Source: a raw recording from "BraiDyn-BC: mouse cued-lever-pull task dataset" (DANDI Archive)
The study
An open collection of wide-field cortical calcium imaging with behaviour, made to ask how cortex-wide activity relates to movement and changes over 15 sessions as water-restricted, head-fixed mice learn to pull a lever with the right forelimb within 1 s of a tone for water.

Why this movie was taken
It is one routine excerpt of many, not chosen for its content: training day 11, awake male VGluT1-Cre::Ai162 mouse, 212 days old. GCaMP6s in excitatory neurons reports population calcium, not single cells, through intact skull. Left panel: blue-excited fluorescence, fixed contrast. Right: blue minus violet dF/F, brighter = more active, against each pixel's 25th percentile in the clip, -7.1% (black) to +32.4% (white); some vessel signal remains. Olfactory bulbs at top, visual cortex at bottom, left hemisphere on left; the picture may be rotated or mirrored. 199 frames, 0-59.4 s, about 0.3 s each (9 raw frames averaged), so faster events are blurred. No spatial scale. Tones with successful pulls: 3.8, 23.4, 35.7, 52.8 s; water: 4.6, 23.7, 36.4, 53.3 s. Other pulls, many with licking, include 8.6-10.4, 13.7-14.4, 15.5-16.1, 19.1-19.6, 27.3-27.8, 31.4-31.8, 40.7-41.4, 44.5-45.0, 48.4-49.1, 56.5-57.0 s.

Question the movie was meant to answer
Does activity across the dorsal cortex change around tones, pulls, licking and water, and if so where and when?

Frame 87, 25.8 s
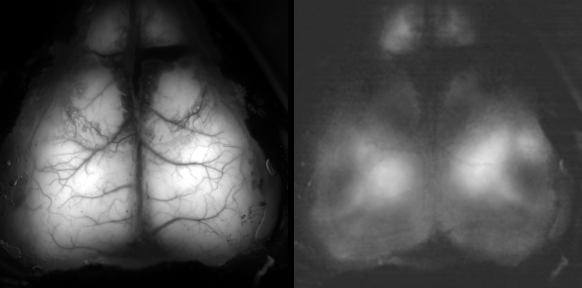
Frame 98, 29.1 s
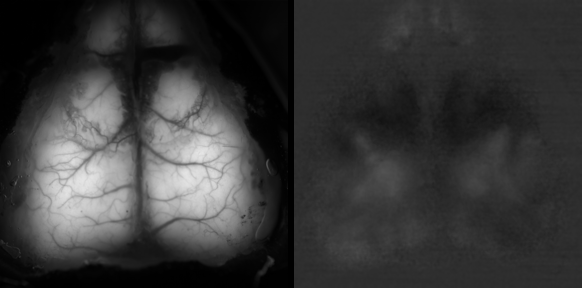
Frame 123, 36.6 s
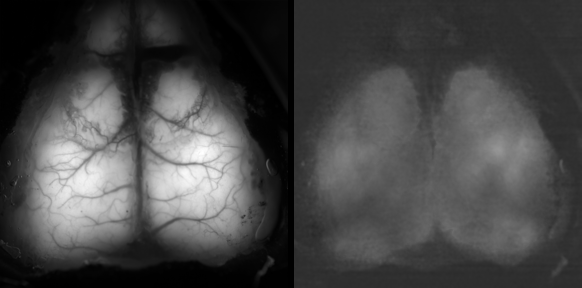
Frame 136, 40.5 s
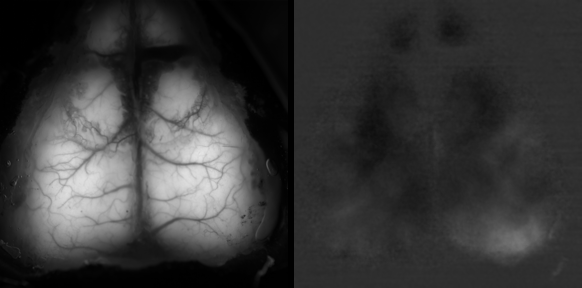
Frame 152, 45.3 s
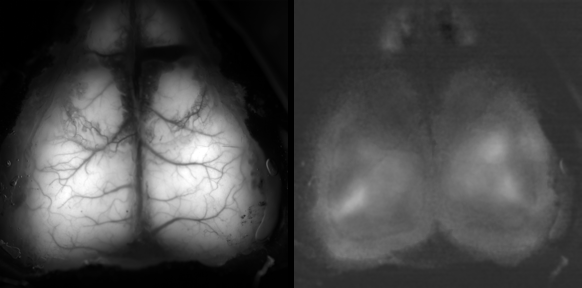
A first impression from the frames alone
Midline frontal-retrosplenial state with sharply suppressed limb cortex, before three of four tones. Frames: from 34.5 to 35.7 s, medial frontal and retrosplenial populations are raised as one midline strip, while limb/trunk cortex on both sides forms compact deep lows. Similar strips appear at 22.8-23.1, 30.6 and 52.2-52.5 s, and weaker ones at 47.4 and 59.4 s. They start before the tones, so the tones cannot cause them. Notes: body load is low in most of these periods. Established: frontal and retrosplenial areas are anatomically linked, and a default-mode-like network is described in rodents. Inference: this could be active quiet readiness with limb cortex held down, a spontaneous mode of a still animal, or trial-timing anticipation. With three or four tones, the link to tones may be chance, or may arise if tones are only given when the animal is still.

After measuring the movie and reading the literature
Midline cortex flashes in pauses between lever pulls
In one-minute clips from four mice, a pattern of active midline cortex with quiet limb cortex grew stronger the longer a mouse had gone without pulling its lever, which is also when the task is set to play its tones, so seeing it before tones does not show that it concerns them.

What can and cannot be said: the pattern is real, but its cause is untested. Tone-free resting sessions, full-session prediction, and pupil or paw tracking were not available.

From 34.5 to 35.7 s, medial frontal cortex is 9-13% and retrosplenial cortex 3-7% above baseline on both sides, while limb/trunk cortex lies 4-7% below, partly at the display floor. Blue light alone gives nearly the same maps in 5 of 5 event frames, and estimated violet is opposite in sign. Averaging or blood correction did not create it, though the baseline choice exaggerates the limb low.

Two time courses are mixed. Limb cortex falls over seconds after a pull, from 13.9% to -5.1%. Six brief retrosplenial peaks occur while it is low, five of them with medial frontal cortex raised. Blue limb signal drops further at three of the six and rises at three, so active suppression is neither shown nor excluded.

Similar frames appear in five of five other movies, one of them contaminated by vessels. In six of six movies the pattern strengthens with time since the last pull. Yet the strict conjunction is rarer than chance over whole clips in six of six, because cortical areas mostly rise together.

The tone link is best explained by scheduling. Each tone waits 3-4 s and a pull adds another 3-4 s. Pre-tone strength over 23 tones is 0.24, against 0.27 in quiet frames, and exceeds the quiet mean in only two of six movies. In 33 gaps matched for delay, tone gaps score 0.04 and others 0.21, p=0.24. Against this, the main movie is one of the two exceptions, and within this mouse tone gaps score slightly higher (0.36, n=7, against 0.24, n=10, difference not tested). Because elapsed time itself predicts the tone, anticipation from timing cannot be excluded.

Preparation for the pull is a strong rival. Medial frontal and retrosplenial signals are both higher in the last second before a pull than 2-3 s before in six of six movies, although the whole template is higher in only three. The nearest paper opened, PMC9671502, reports seconds-long activity changes in motor and limb cortex before self-initiated pulls. What remains new is a description, from one clip, of brief midline activations on top of the limb low. A default-mode label is inference: frontal-retrosplenial coupling in quiet frames is weak (0.15, 0.20) in this mouse's other two sessions.

In sum, this is a recurrent between-pulls pattern of a familiar kind in six clips from four mice, with a tone association that the schedule can largely explain.

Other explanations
1. Preparation of the next pull. FOR: in 6 of 6 movies both M2 and RSC are higher 0.3-1 s before a pull than 2-3 s before (main: M2 5.3 against -0.8%; RSC 1.7 against -0.9%); Mitelut et al. found widefield changes and a negative phase seconds before pulls, limb cortex most informative. AGAINST: the whole template is higher in that second in only 3 of 6; with time since pull included, slopes on time to next pull are inconsistent (+0.26, -0.07, +0.09, 0.00, 0.00, -0.30); limb is already rising before the pull in 5 of 6. Bins of 0.3 s may let movement onset leak in. About 45% for the midline part.
2. Anticipation from elapsed time. FOR: 3-4 s is predictable and template strength grows with time since pull (6 of 6). AGAINST: passive settling after movement gives the same curve; no direct evidence. Not separable here; about 15%.
3. Default-mode-like event. FOR: M2 and RSC areas; r=0.73 in 31 low-limb frames. AGAINST: RSC follows limb over whole clips in 6 of 6 (r 0.57-0.94); M2-RSC r in quiet frames is at least 0.5 in 4 of 6 but only 0.15 and 0.20 in this mouse's other two sessions. A label, not tested.
4. Active limb suppression. FOR: blue limb drops at 3 of 6 RSC peaks. AGAINST: rises at 3 of 6; gradual fall after pulls. About 20%.
5. Blood flow, vessels, motion. AGAINST: present in blue alone, opposite in estimated violet, bilateral and compact. FOR: explains several hits in rec_16130807. Under 5% in main.
6. Display baseline: exaggerates how 'held down' limb looks, not the midline rise.
7. Unseen small movements (whisking, grooming, posture): open.
Rivals 1-4 overlap.

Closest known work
Nearest: PMC9671502 (opened; Mitelut et al. 2022), widefield imaging of self-initiated lever pulls. Same: slow, stereotyped activity seconds before pulls in motor and limb cortex, a negative phase, fewer body movements beforehand. Differs: no tone; no midline strip in the passages read. Left as new: only the description of brief M2-RSC activations on top of the limb low (5 of 6 RSC peaks in one clip).
PMC12871110 (opened; preprint): localised retrosplenial motif and a parietal-retrosplenial motif, the latter active about 1 s before spontaneous movement. Differs: no M2 plus limb-low conjunction described.
PMC3220684 (opened) and PMC9931216 (opened): cingulate-retrosplenial coupling in rats. Differs: species, method.
PMC9876570 (opened): awake peri-ripple changes strongest in agranular RSC; a lead only, voltage falls after ripples.
PMC8186564 (opened): MOs, ACAd and RSPd among the earliest areas before licks; visual task.
PMC11116703 (opened): retrosplenial ICA components, strongest under anaesthesia.
PMC5328594 (opened): maps RSC, cingulate, M2; pattern not described in passages read.
PMC9201596, PMC8150331: not in the open collection. PMC8285666, PMC7142160: abstracts only.

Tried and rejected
- Threshold test (limb below 33rd percentile, M2 and RSC above median): 1-17 frames per movie, fewer than the circular-shift mean (14.9-29.1) in 6 of 6. Areas mostly rise and fall together, so the conjunction is under-represented overall. This counts against a strong antagonistic state.
- Circular shifts over all frames make tones look locked (p<0.01 main and rec_16130947, 0.03 rec_16131080; 0.07, 0.07, 0.14 in the rest). Not used, since tones are scheduled into pull-free time.
- Gap length against template rho -0.49, p=0.003: short gaps truncate the window, and mice differ in gap length.
- Limb fall after pulls is monotonic to 4 s in 4 of 6 movies; it rebounds to +4.7% at 3-4 s in rec_16131077 and fluctuates in rec_16130866.
- ROIs and template in other mice were aligned by a midline shift only.
- Could processing have made it? Averaging 9 raw frames means one-frame flashes are at the sampling limit, so their order and duration are not resolved. The 25th-percentile baseline and display floor affect apparent limb depth. Skull scatter blurs borders. None produces the bilateral M2-RSC rise, which is in blue alone.
- Blue saturation affects 5-8% of limb values at the bright end, not the lows.
- Not run: hit/miss prediction (too few trials), resting-state sessions (not among the movies).

